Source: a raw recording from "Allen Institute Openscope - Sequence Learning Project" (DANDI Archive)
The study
Head-fixed mice on a running wheel passively watch three 2 s greyscale natural movie clips (A, B, C) while two-photon microscopy images four visual cortical areas at two depths each. Random-order sessions precede and follow training on repeated A-B-C. The collection was made to ask whether cortical neurons come to predict a learned sequence, and whether this is common to several areas.

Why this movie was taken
It is one excerpt of many, not chosen for its content: a random-order session after four recorded training sessions, 54 min in. Awake female mouse, 168 days old, Cux2-CreERT2;Camk2a-tTA;Ai93(TITL-GCaMP6f); anteromedial visual cortex (AM), one plane 280 µm deep. GCaMP6f in upper-layer excitatory neurons brightens when a cell fires. Left: fluorescence, fixed contrast. Right: same field as dF/F against each pixel's median in this clip, 0% black to +24% white; flickering speckle is noise. 161 frames, about 0.37 s apart (4 raw frames averaged), 0-59.58 s; 1.2 µm pixels. Motion-corrected, smoothed; no bleaching correction. Stimuli change about every 2 s (grey from 6.8 to 10.9 s, A from 10.9 to 20.9 s, otherwise mixed). Wheel record: still until about 9 s, running about 9-51 s (3 s means up to 63 cm/s), then still.

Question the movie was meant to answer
Which parts of the field change in fluorescence, when, and is there any relation to the clips, grey screen or running?

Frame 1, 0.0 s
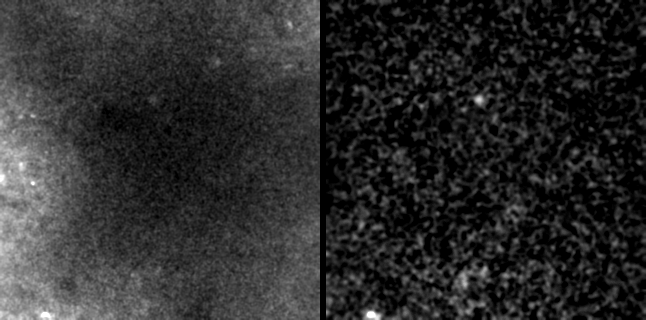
This plane lies 280 µm deep in area AM, a higher visual area, probably near the border of layers 2/3 and 4. Cux2-lineage excitatory neurons here carry GCaMP6f. When such a neuron spikes, calcium enters through voltage-gated channels, binds the sensor and brightens it within tens to hundreds of milliseconds; the signal then fades over roughly a second as calcium is cleared. Each 0.37 s frame therefore reports recent bursts rather than single spikes. Axons and dendrites between the somata add a diffuse neuropil signal. AM neurons receive visual input from V1 and other cortical areas and, in other studies, are also modulated by locomotion and arousal, so clips, grey screen and running could each change activity.

The mouse is now still and watching mixed clips, and the population is mostly quiet. One soma-sized source at the field's lower edge is well above its clip median and bright in raw fluorescence, so that neuron has probably just fired. A second compact source above the centre is also raised, though faint in the raw image, and a diffuse patch near the lower edge may be weak neuropil activity. Baseline fluorescence is strongest along one side and low centrally, perhaps from overlying vessels or uneven expression; this is not itself a map of firing.

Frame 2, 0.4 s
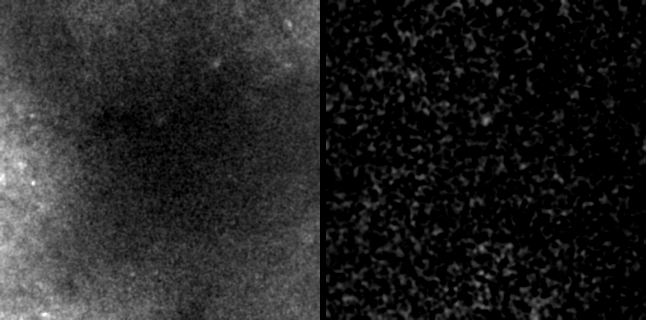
Activity falls back rather than spreading, and no group of neurons visibly joins in while the mouse sits still. The neuron at the lower edge dims in raw fluorescence and drops to about its clip median within one 0.37 s frame. A brief spike burst whose calcium is already being cleared could explain this, but the fall is fast for such a large GCaMP6f signal. Because the cell lies at the field's margin, slight tissue movement could also have carried it in and out of the plane, so the earlier "probably just fired" should be only "possibly".

The compact source above the centre is no longer raised. A fainter one appears a few cell widths away, while fixed landmark cells hold their positions, so this is probably a second weakly active cell or process, seen in only one frame. The diffuse background also drops slightly across the field, including the lower patch; this could be less neuropil activity or a small focus change.

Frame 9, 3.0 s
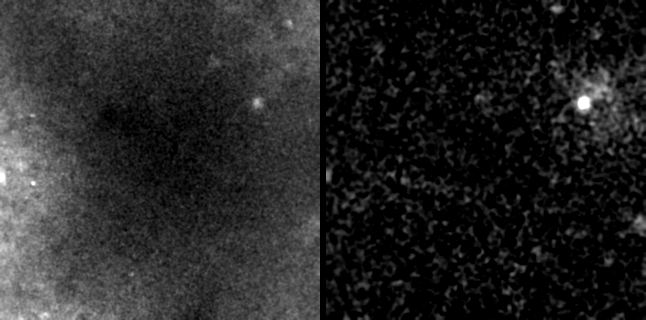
Individual neurons now fire one after another rather than together, the sparse activity typical of upper-layer cortex, while the mouse still sits and watches mixed clips. A neuron cut by the left field edge brightens from 0.7 s, is strongest around 1.5 s and has mostly faded by 2.6 s. This graded rise and decay fits spike-driven calcium entry and clearance better than tissue movement. A weaker source at the opposite edge follows, strongest near 2.6 s and dimming by 3.0 s.

A third neuron, in the upper part of the field, then lights up within one frame. Its soma is also clearly brighter in raw fluorescence, so it probably fired a strong burst. The dimmer, lopsided halo appearing with it may be calcium in its own dendrites, co-active neighbouring neuropil or out-of-focus light. Running cannot explain these events; clip content could, but single occurrences cannot show tuning.

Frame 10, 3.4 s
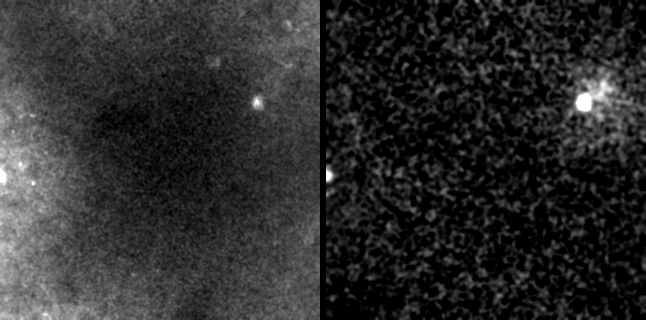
The upper neuron keeps firing, or at least is still accumulating calcium: its soma is brighter in raw fluorescence than at 3.0 s. Continued spiking across both frames is more likely than a single burst at onset, since GCaMP6f would usually be near its peak or already fading by now, although the burst could have begun late in the previous frame.

The surrounding halo persists and strengthens on one side, with a brighter patch one to two soma widths away. Out-of-focus light from the soma alone should be more symmetrical, so calcium in the cell's own dendrites or in neighbouring co-active neuropil becomes likelier; no process can be traced clearly enough to choose.

The neuron cut by the left field edge brightens again after nearly fading, suggesting a second bout about 2 s after its first. That is close to the clip interval, but two events cannot establish stimulus locking. The source at the opposite edge has faded, and most of the field stays quiet.

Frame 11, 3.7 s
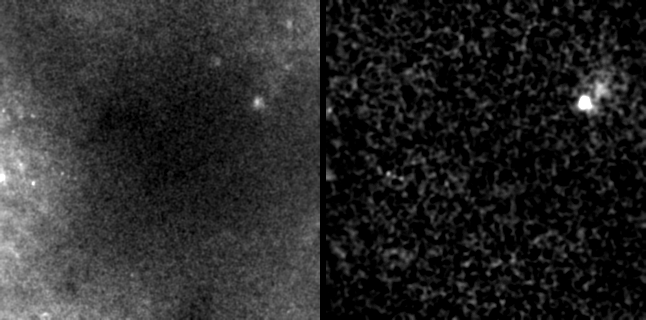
The upper neuron has probably stopped its strongest firing, and calcium is now being cleared. Its soma is dimmer in raw fluorescence than at 3.4 s, yet still above the top of the dF/F scale, as expected when GCaMP6f decays over several frames. A few further spikes during the decline cannot be excluded.

The broad halo has largely faded, while the patch one to two soma widths away persists as a more distinct spot. That suggests two components: a diffuse signal, from neuropil or out-of-focus light, and a separate local source, perhaps a dendrite or a second cell just out of focus. Their shared timing does not show that they are connected.

The neuron cut by the left edge looks much weaker in dF/F, but in raw fluorescence it dips only slightly, from about 8% to 6% above its median. Its second bout therefore probably continues at a lower level. No new neuron clearly joins in.

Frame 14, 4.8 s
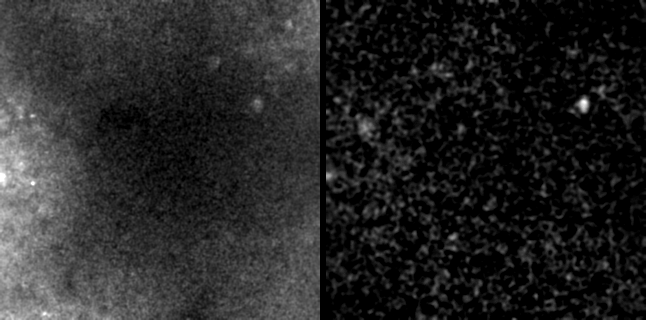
The upper neuron continues to clear calcium, with no sign of another strong burst. Its soma dims most by 4.1 s, then more slowly, and is still about 16% above its median at 4.8 s, about 1.4 s after its peak. A slow tail fits GCaMP6f after strong firing, although a few late spikes could prolong it. The neighbouring patch sinks towards the noise by 4.5 s, but it began several times weaker than the soma and falls roughly in proportion to it. Its earlier disappearance is therefore no evidence of faster clearance, and its identity stays open.

The neuron cut by the left edge stays modestly raised through 4.5 s, then weakens. Since the field hardly shifts sideways, its second bout is more likely prolonged or repeated firing than tissue movement.

Toward that side, a diffuse, roughly soma-sized patch emerges faintly at 4.5 s and is clearer at 4.8 s, probably local neuropil or an out-of-focus cell becoming active. The mouse is still stationary, so activity remains sparse and shifting without running.

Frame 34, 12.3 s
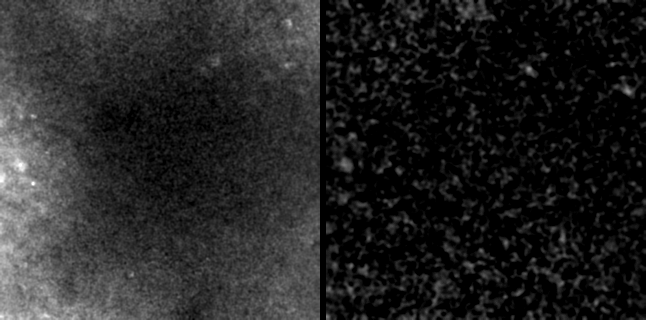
AM is nearly silent for most of the grey screen, but one neuron begins to fire before the grey ends. The upper neuron clears its calcium by about 6.7 s, and a source at the opposite edge is briefly raised at 6.0 s; the patch seen at 4.8 s is gone by then. From 6.8 to about 10 s no soma fires strongly. Loss of visual drive would explain this, though such sparse activity could also lapse by chance.

At 10.4 s a previously dim neuron in the upper corner brightens clearly, also in raw fluorescence. It peaks at 10.8 s, roughly 40% above its median, and is already fading at 11.2 s. Clip A starts only at 10.9 s, so A did not trigger this burst. Running began at about 9 s, so locomotor or arousal drive is a better candidate, but one event cannot show it.

Weak, separate events follow once A is on. A soma-sized source cut by the lower edge, far along that edge from the neuron active at 0.0 s, rises at 11.2 s, within 0.3 s of clip onset. A cell towards one side is raised at 11.9 s, and the soma in the bright lateral region starts to rise at 12.3 s.

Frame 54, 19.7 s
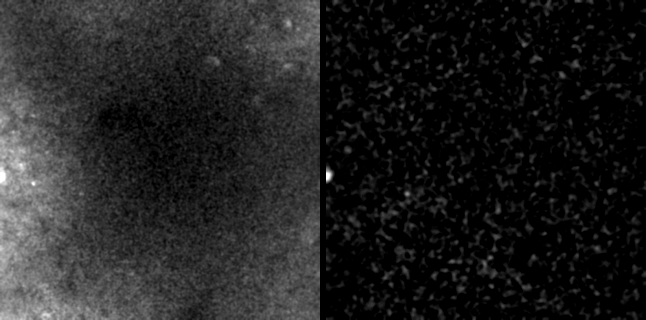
One neuron now responds to each presentation of clip A. The soma-sized source cut by the lower edge, first raised at 11.2 s, brightens again at 13.4, 15.3, 17.1 and 19.4 s. Each rise comes within half a second of an A onset, reaches about 9–15% and largely fades within a second. Five small transients for five presentations, confined to one spot, fit visually driven spiking far better than chance, focus change or stray screen light. The same source did not rise at the C and B onsets before the grey, so it probably prefers A. Because A simply repeats here, the response could be sensory and needs no learned prediction.

Other firing follows A less reliably. The soma in the bright lateral region peaks at 12.7 s and fades by 13.8 s, and a source near the upper border is raised briefly at 18.2 s. The first left-edge neuron, little changed during the earlier A presentations, is raised from 16.8 s and stays so through 19.7 s with only shallow dips, suggesting prolonged firing.

The diffuse background dips at 13.4 s and rises at 16.0 s. Running-related focus shifts could explain this as well as neuropil activity.

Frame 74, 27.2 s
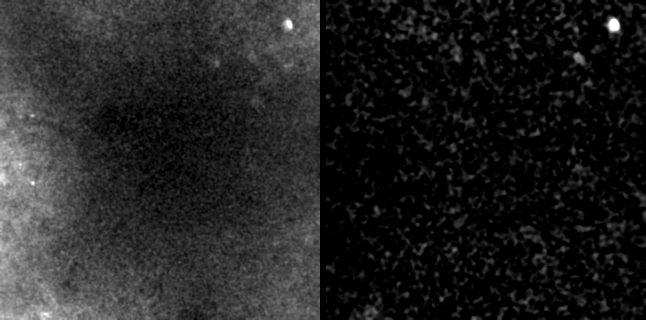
Several separate neurons now burst while most of AM stays quiet and the mouse runs. A neuron beside the bright lateral region fires at 20.1 s, late in the last repeated A, brightening by about 30% within one frame and fading through 20.9 s. The first left-edge neuron is still raised then and has mostly faded by 22.3 s.

During the two C presentations a cell near the upper border is raised at 22.0 and again at 23.8 s, about 1 s into each. The upper-corner neuron is weakly raised with it at 22.0 s and bursts strongly at 23.8–24.2 s, when a soma by the dim central region also fires. Shared timing suggests common visual or local input to these cells, without showing a connection.

The upper-corner neuron is back near its median by 25.7 s, then bursts again from 26.1 s, peaks at 26.4 s and is still raised at 27.2 s. This is two bursts with calcium clearance between them, not sustained firing. The second falls about 1.2 s into A, so its firing is not restricted to C. Running began long before and cannot alone set these onsets.

The lower-edge neuron that followed A does not rise at either C onset and shows a weak rise at 25.3 s, after A returns.

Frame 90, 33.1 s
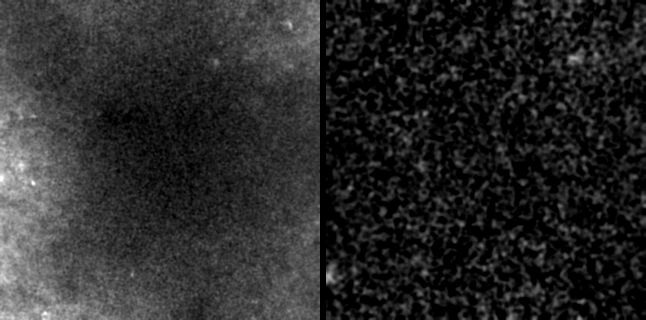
The upper-corner neuron clears its calcium while another neuron, cut by the left edge about 120 µm from the first left-edge cell, has two bouts. The corner soma falls steadily and is near its median by 28.7 s. At 30.2 s it is raised again, but only as a crescent. This could be a weak burst, perhaps seen mainly in cytoplasm because GCaMP6f is largely excluded from nuclei, or a slight change in focus in the running mouse.

The second left-edge neuron begins to brighten at 27.6 s, about 0.7 s into a single grey presentation, and is strongest at 29.0 s. It is near its median by 30.5 s, rises again at 31.7 s, 0.8 s into the next grey, peaks at 32.0 s and is still weakly raised at 33.1 s. Activity during grey, or after a clip disappears, is possible. However, the cell was silent during the longer grey at 6.8–10.9 s, and its first peak comes as A returns, so the relation is unsettled. The first left-edge neuron stays quiet.

The lower-edge neuron that followed A is raised again at 29.0–29.4 s, just after the A onset at 28.9 s, and not at either grey onset. A weak source near the corner neuron, also raised at 27.2 s, returns at 33.1 s.

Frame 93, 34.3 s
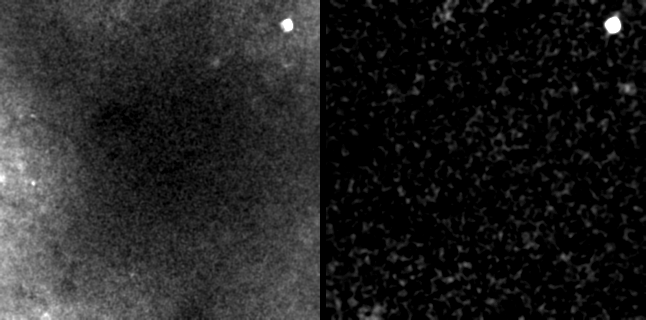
The upper-corner neuron fires another strong burst while the mouse keeps running. Near its median at 33.5 s, its soma is past the top of the dF/F scale at 33.9 s and very bright in raw fluorescence, and stays so at 34.3 s. Such a steep rise in place fits spike-driven calcium entry far better than tissue movement. The dim crescent at rest becomes a filled soma, although display clipping could hide a dimmer nucleus.

Short, thin extensions leave the soma at 33.9 s and mostly fade by 34.3 s. They are probably proximal dendrites carrying the same calcium rise; their smaller volume usually clears faster, but their weaker signal would also be lost sooner.

Two adjoining patches at the upper border brighten in the same frame, then fade. One lies where a cell was raised together with this neuron at 22.0 and 23.8 s, so shared input becomes likelier. Clip C began at 32.9 s, so this burst starts about 1 s into C, as those two events did. Later content of C could drive it, but the neuron also burst during grey at 10.4 s and A at 26.1 s, and was silent for C at rest.

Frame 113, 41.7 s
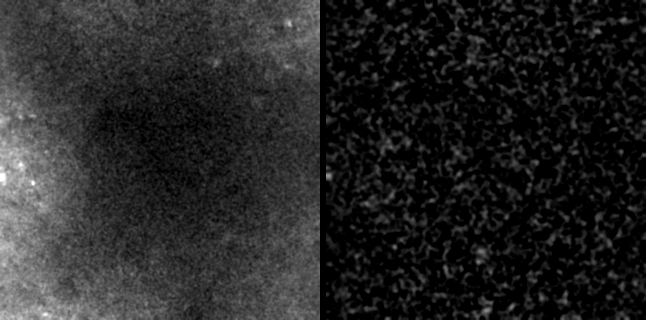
The upper-corner neuron ends its strong burst and clears its calcium, and firing passes between other single cells while the mouse runs. The corner soma falls through 35.0 s and is near its median by 36.1 s. A separate neuron cut by the nearby upper border then fires, rising at 35.7 s to about 35% above its median at 36.1 s and mostly fading by 36.5 s. A weak, diffuse soma-sized patch beside the bright lateral region is raised at 35.4 s.

The first left-edge neuron is raised at 36.9 s, weaker at 37.2 and raised again at 37.6 s. Surrounding background also rises then, so local neuropil or focus may contribute.

After a lull, the neuron beside the bright lateral region that fired at 20.1 s fires again. It starts to rise at 39.8 s, peaks at 40.2 s and fades through 41.0 s. Both bursts began about 1 s into A, but most A presentations evoked nothing in it, so any drive by A is unreliable.

The lower-edge neuron is raised clearly at 39.1–39.5 s, just after an A onset, with a weak rise at 37.2 s after the previous one and none after the A at 34.9 s. Its preference for A therefore persists but not every presentation succeeds.

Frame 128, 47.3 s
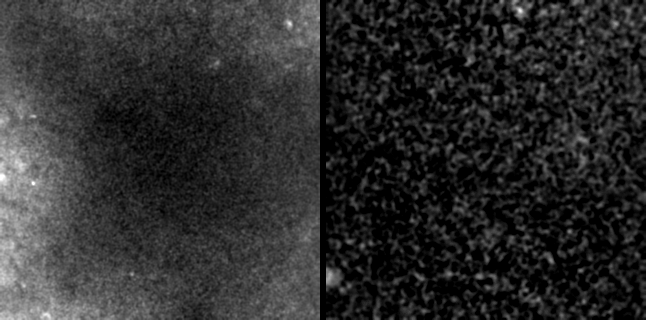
Activity keeps passing between individual neurons while the mouse runs. Late in a C presentation, at 42.5 s, a neuron in the corner opposite the repeatedly active one fires strongly, also brightening in raw fluorescence, together with a source cut by the nearby field edge and a small one deeper in the field. As it fades, a spot about one soma width away rises, strongest at 43.2–43.6 s, so a neighbouring cell has probably fired in turn. Their closeness suggests shared input but does not show it.

The repeatedly active upper-corner neuron then fires twice: at 44.3 s, late in a B presentation, and again with a peak at 45.4 s, under grey, before returning to its median by 46.2 s. A source in the lower field is raised at 44.3 and 45.8 s, close to both events. The neuron at the adjacent upper border that fired at 36.1 s is raised at 46.2 s, again after the corner neuron rather than with it. The corner neuron's bursts are thus not tied to C.

The second left-edge neuron is raised at 47.3 s. The lower-edge neuron does not rise at these C, B and grey onsets, consistent with a preference for A. Background dips broadly at 44.7–45.1 s and rises, mainly on the upper side, at 47.3 s; focus is as plausible as neuropil activity.

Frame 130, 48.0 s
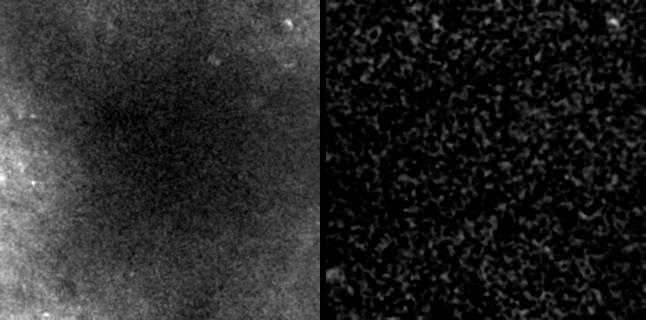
The repeatedly active upper-corner neuron probably fires again, but weakly, about 2.6 s after its last clear burst. Its soma is near its median at 47.7 s and moderately raised at 48.0 s, brighter in raw fluorescence too, but only as a crescent, as at 30.2 s. A few spikes could explain this. However, nearby resting somata also show crisper rims at 48.0 s, and a small spot in the lower field fades, so a slight focus shift in the running mouse may contribute.

The second left-edge neuron, the one active around 29 and 32 s, falls from about 10% to 5–7% above its median, which fits calcium clearance after a modest burst. A compact source near the upper border is gone by 47.7 s, so it was brief.

The upper-side background rise reverses over the same frames without somata joining in, leaving neuropil activity and focus equally possible. The mouse is still running, so running continues without population-wide recruitment.

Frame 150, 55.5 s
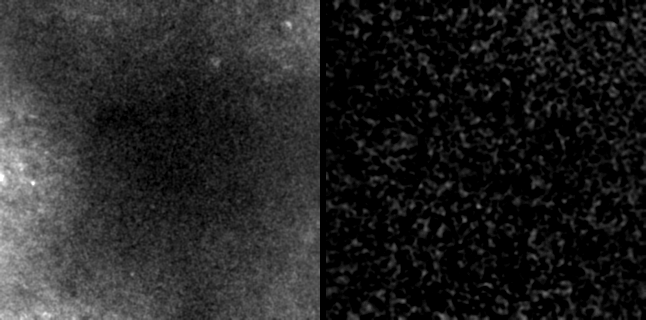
A few separate neurons keep firing as the mouse stops running at about 51 s. The upper-corner neuron is near its median by 48.4 s, so its weak event was brief. The neuron beside the bright lateral region fires at 50.3 s, dips, and is raised again at 51.0–51.4 s. As at 20.1 and 39.8 s, it starts in the second half of an A presentation, so later content of A may drive it, though most A presentations evoked nothing. The lower-edge neuron gives no clear response to this A. The upper neuron that fired at 3.0 s is weakly raised at 51.0 s, just after B begins.

Background rises broadly at 51.4–51.8 s and reverses by 52.9 s. A focus shift as the animal halts is as plausible as neuropil activity.

At rest, a source near the edge of the dim central region is raised at 52.9–54.4 s, and the first left-edge neuron at 53.6–54.4 s. At 54.4 s an upper-field soma is raised for a single frame, with a lesser rise just before. It lies about 70 µm from the neuron that fired at 3.0 s and is a different cell. All are near their medians by 55.5 s, so running and rest both contain sparse, brief firing.

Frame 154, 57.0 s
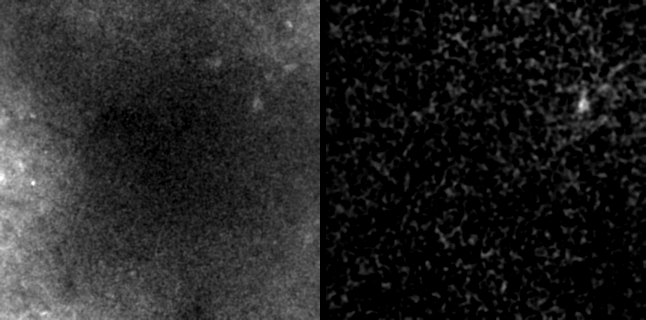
AM stays almost silent through a grey presentation, then the upper neuron that fired at 3.0 s fires again. No soma stands out from 55.5 to 56.6 s, while the screen is grey. Two compact spots near the bright lateral region rise only at 56.6 s, perhaps small processes or a slight focus change.

At 57.0 s the upper neuron's soma brightens within one frame, in raw fluorescence too, so a spike burst is likely. It occupies the same place as at 3.0 s, well away from the soma raised at 54.4 s. Its outline tapers at one end, probably into a proximal dendrite. A faint, lopsided halo and a streak toward the nearby corner appear with it, recalling the halo at 3.0 s; they could be its own dendrites or co-active neuropil, and no continuous link to the soma is clear.

The mouse has been still for about 6 s, so running does not explain this burst. Clip B began at 56.9 s, and the burst at 3.0 s also followed a B onset, at 2.8 s. An onset response to B is possible, but B at 42.9 and 46.9 s evoked nothing in this cell and B at 50.9 s only a weak rise.

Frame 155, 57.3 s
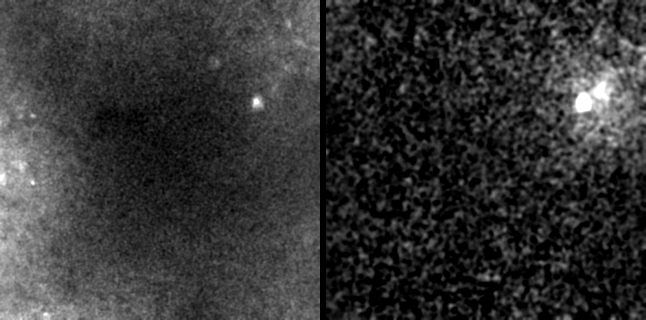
The upper neuron's burst strengthens sharply: its soma goes from moderately raised to past the top of the dF/F scale in one frame and becomes one of the brightest cells in raw fluorescence. Calcium is rising faster than it is cleared, so spiking probably continued after 57.0 s or mostly fell between these frames.

The patch one to two soma widths away, only faint at 57.0 s, is now also strongly raised but barely visible in raw fluorescence. It could be a dendrite of this cell or a second neuron just out of focus. The halo widens to several soma widths, stronger on the patch's side, so out-of-focus light from the soma alone is an incomplete explanation; co-active neuropil probably contributes.

Soma, patch and halo repeat the arrangement at 3.0–3.4 s in the same places, so the same local set of structures is active in both bursts. Background also rises by a few per cent elsewhere while some resting landmarks dim, suggesting a small focus shift. No distant neuron clearly joins in, and the mouse remains still.

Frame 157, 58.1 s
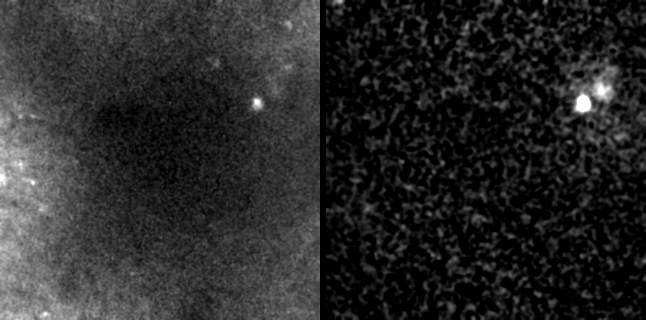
The upper neuron's burst peaks at about 57.7 s and calcium clearance begins. In raw fluorescence the soma roughly doubles at 57.7 s and has clearly dimmed by 58.1 s, although it stays above the top of the dF/F scale throughout. This peak is higher than the one at 3.4 s, so the neuron probably fired more spikes this time.

The neighbouring patch peaks with it, reaching about soma size at 57.7 s, then shrinks to a small core by 58.1 s. It falls in roughly the same proportion as the soma, so its shrinking reflects a weaker signal nearing the noise rather than demonstrably faster clearance. The halo, by contrast, more than halves in this one frame, as after the burst at 3.0–3.4 s, which favours a separate neuropil component. The patch is thus a recurring local partner, either this cell's own dendrite or a second cell.

A thin process near the upper corner, also visible in raw fluorescence, is clearest at 57.7 s and gone by 58.1 s. It may be an active dendrite or axon, but background falls across the field in that same frame, so a focus shift could contribute. No distant neuron joins in while the mouse stays still.

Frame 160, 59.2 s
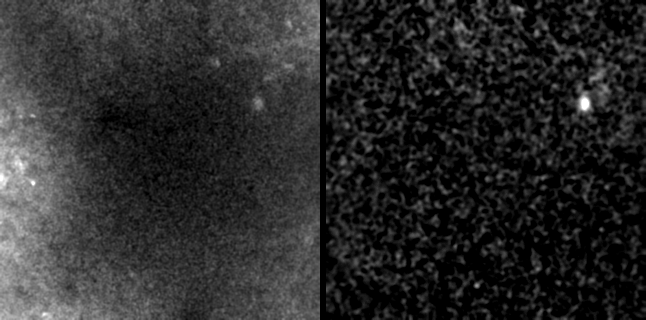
The upper neuron has probably ended its strong firing and is clearing calcium, with no sign of a second burst, although clip B starts again at 58.9 s. Its soma dims step by step in raw fluorescence from 58.1 to 59.2 s, with a decay time of roughly 1 s. It still exceeds the top of the dF/F scale at its core, about 2 s after the burst began. The raised area narrows because the weaker margins fall first, not because the cell shrinks. A few late spikes could prolong this tail.

The neighbouring patch fades steadily and is nearly lost in the noise by 59.2 s. It stays at roughly a third of the soma's rise as both decline, so the two clear calcium at similar rates and the patch only seems to end first because it is weaker. This fits a process of the same cell or a second cell equally well. A faint curved extension leads away from it at 58.5 s, which slightly favours a dendrite or other process, but it is close to the noise and no link to the soma is visible.

A small source near the upper border is raised only at 58.8 s, perhaps a brief local event or a focus change. The mouse is still, and activity stays sparse.

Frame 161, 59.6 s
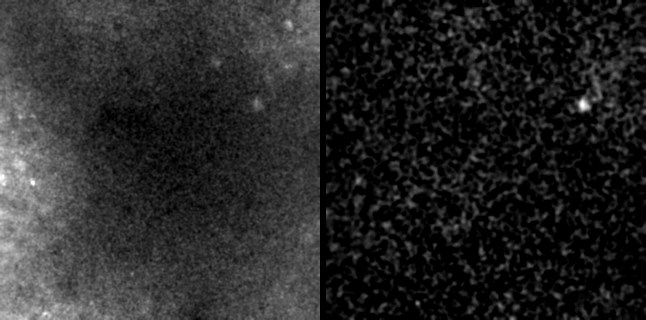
The upper neuron keeps clearing calcium and shows no new burst, although clip B has just been repeated. Its soma is dimmer in raw fluorescence than at 59.2 s and its dF/F core is less intense, yet it stays clearly raised about 2.6 s after the burst began. Strong firing followed by slow GCaMP6f decay explains this best, though a few late spikes remain possible. A faint streak beside the soma, where the patch was, could be residual calcium in a process, but it is close to the noise. A weak spot in the bright lateral region is too small to count as firing, and the background dims slightly without any neuron joining in.

The clip therefore ends as it began, with the mouse still and activity confined to scattered cells. Across the minute, individual neurons burst during both rest and running, without population-wide recruitment. Grey did not silence the field consistently, because neurons also fired during several grey presentations. One lower-edge neuron did follow most onsets of clip A and no other stimulus, so clip preference is visible in at least one cell; sequence prediction cannot be judged here.

